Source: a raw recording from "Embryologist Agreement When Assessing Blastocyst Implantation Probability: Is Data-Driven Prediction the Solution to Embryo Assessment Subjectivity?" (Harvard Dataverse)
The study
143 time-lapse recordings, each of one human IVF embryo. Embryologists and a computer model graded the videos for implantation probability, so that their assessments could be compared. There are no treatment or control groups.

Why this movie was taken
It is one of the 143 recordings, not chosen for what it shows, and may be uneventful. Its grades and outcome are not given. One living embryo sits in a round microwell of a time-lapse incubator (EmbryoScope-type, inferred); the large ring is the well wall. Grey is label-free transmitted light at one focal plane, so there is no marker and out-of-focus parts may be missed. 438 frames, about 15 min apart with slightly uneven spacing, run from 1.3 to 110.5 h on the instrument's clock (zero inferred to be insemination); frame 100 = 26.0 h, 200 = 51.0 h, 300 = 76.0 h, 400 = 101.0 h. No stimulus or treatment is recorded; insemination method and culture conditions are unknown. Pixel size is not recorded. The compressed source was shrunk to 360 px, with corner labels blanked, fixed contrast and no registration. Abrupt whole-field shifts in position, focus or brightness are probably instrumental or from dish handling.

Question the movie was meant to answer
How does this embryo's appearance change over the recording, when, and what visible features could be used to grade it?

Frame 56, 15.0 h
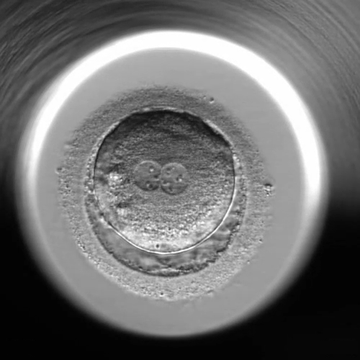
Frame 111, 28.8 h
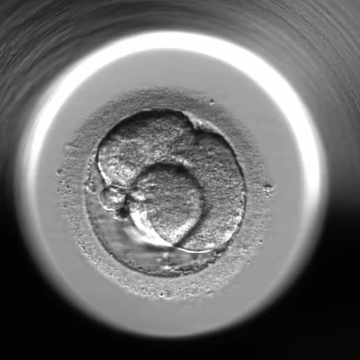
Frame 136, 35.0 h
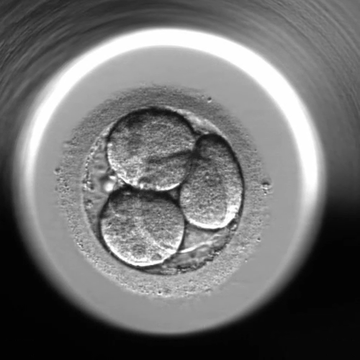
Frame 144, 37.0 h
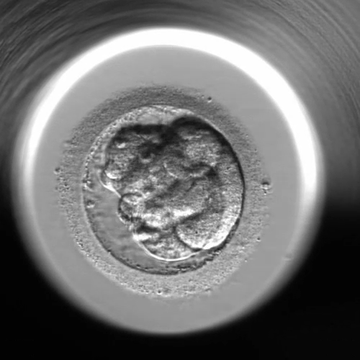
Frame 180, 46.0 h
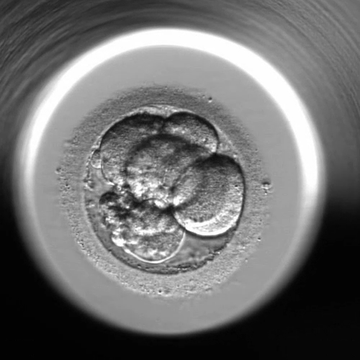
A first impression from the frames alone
The first mitosis is completed in two steps, giving three cells within about 1.5 h. Seen: two smooth cells exist by 22.8-23.0 h; from 23.5 h only one ruffles and pinches, and three unequal outlines are present by 28.8 h. The two smaller cells later persist as whole cells. Established: about one hour is too short for a full S phase. Inference: one half regressed into a second furrow from the same mitosis (for example a tripolar or late-resolving spindle), so an apparent two-cell stage preceded the three-way partition. The delay between furrows separates this from simultaneous trichotomous cleavage and suggests that spindle midzones can fire furrows sequentially.

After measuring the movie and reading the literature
One early cell splits again an hour later
In this one human embryo, the egg divided into two cells and about an hour later one of the two split again while its sister stayed whole for about ten hours, a pattern clinics already record as "fast" or "precocious" cleavage.

The mechanism cannot be tested here: there is no chromatin or spindle label and only one focal plane. What follows is one embryo, the only clear case in four movies.

The event is real. Two visible pronuclei vanish between 20.0 and 20.25 h, and the zygote stays undivided until 22.5 h. By 22.75-23.0 h two smooth, near-equal cells exist (left/right volume about 1.08). At 23.25-23.5 h a notch with blebs forms in the left cell alone; it is constricted at 23.75 h and shows a closed lobe at 24.0 h, while its sister stays smooth. The delay is about 0.75-1.25 h. One correction: at 24.0-24.25 h the dividing half briefly has three lobes, then settles into two cells plus fragments by about 24.5 h, well before the 28.8 h cited.

The second step bisected a half: the two small cells together have about 1.03 times the big cell's volume. Absolute volumes drift by about 20% between frames, so only the ratio is usable. The big cell divides at 33.25-33.5 h; the small cells ruffle and fragment together about 3 h later.

Meaning is less secure. One hour cannot hold a normal cycle (10-12 h) and is shorter than the 135 min from pronuclear breakdown to anaphase. Both furrows therefore most likely belong to one M phase; this is inference. Against a spindle-led account, neither small cell shows a clear single nucleus, where the big cell shows a nucleus-like disc, and the transient third lobe could be disordered contraction. A furrow leaving a product without a proper nucleus is a serious rival, since anuclear blastomeres arise in multipolar bovine cleavage. That midzones fire furrows in sequence is untested.

Of three other movies, none is a clear repeat: one is loosely similar, one has a clean two-cell stage of about 9-10 h, one cannot be scored.

The pattern is established. It is called fast cleavage, with 1,587 embryos separated from instant three-way cleavage in one study, or precocious cleavage; cycles of dozens of minutes are noted elsewhere. Survival to blastocyst, as here, is reported for a minority. The source paper could not be found, and the record does not mention it.

What remains is a well-resolved example of a known abnormality. Chromatin and spindle imaging, or copy number of all three cells, would be needed to decide the cause.

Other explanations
Probabilities are exclusive of one another and of the 0.6 above.
1. The second furrow partitions cytoplasm, leaving one product without a proper nucleus: 0.25. For: no clear nucleus in the small cells, transient lobes; anuclear blastomeres follow multipolar division in cattle (PMC9528162). Against: both small cells enter strong cortical activity together at 36-36.75 h, though a cytoplasmic clock could do this.
2. A true second mitosis after a drastically short interphase: 0.08. For: clinical papers allow "two consecutive mitoses" (PMC11180787). Against: about 1 h is less than the 135 min from pronuclear breakdown to anaphase alone (PMC9643329).
3. Simultaneous three-way cleavage with a third cell hidden out of focus: 0.05. Against: the left outline is a full half-sized ellipse at frames 87-88 and narrows progressively. One plane cannot fully exclude it.
4. Focus, frame or compression artefact: under 0.01. Against: consecutive consistent frames, stable background, persisting cells.

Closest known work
Nearest: PMC11180787 (opened passages): "fast cleavage" = zygote to two cells, then one blastomere divides again within 5 h; 1,587 embryos, contrasted with 922 instant tripolar cleavages; 6.81% gave usable blastocysts. Same: the sequence and its separation from simultaneous cleavage. Differs: no claim that one spindle fires two furrows.
PMC10544495 (opened passages): "precocious" cleavage = normal 1-to-2 division followed by a premature one giving three or more; 85 of 843 embryos (10.1%) went from one to three cells, largely precocious or multipolar. Same class.
PMC5132229 (opened passages): direct unequal cleavage pools three-way cleavage with intervals of 5 h or less; 9.8% at first cleavage.
PMC5575028 (opened passages): tripolar mitosis with chromosome maps, scored by three furrows; no sequential furrowing in the passages read.
PMC5081708 (opened passages): notes cycles of "dozens of minutes" and excludes those embryos.
PMC9528162 (opened): bovine live imaging; private parental spindles, two spindles forming 50 min apart (in a zygote with three pronuclei), anuclear blastomeres. Candidate mechanism, other species.
PMC9643329 (opened passages) and PMC11199590 (opened passages): live human first mitosis; multipolar segregation, occasionally two metaphase plates; in the latter only 1 of 5 multipolar segregations gave direct cleavage. No sequential furrows in the passages read.
Left as new: nothing at the level of the pattern; only an untested mechanistic suggestion.

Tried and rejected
Frame duplication, focus jump or whole-field shift: rejected by frame differences. No averaging or projection was used for the timing; the single focal plane and 15-min sampling could hide a lobe or shift times by a frame, but could not create two persisting cells. A third cell already present at frame 87: unlikely from outline size and progressive narrowing. Third outline as a small fragment: rejected on volume (smaller cell 0.48 of the big cell). Counting nuclei with three-frame averaging and band-pass filtering: a nucleus-like disc in the big cell only, ambiguous small discs in the small cells; failed test, nuclear status left open.

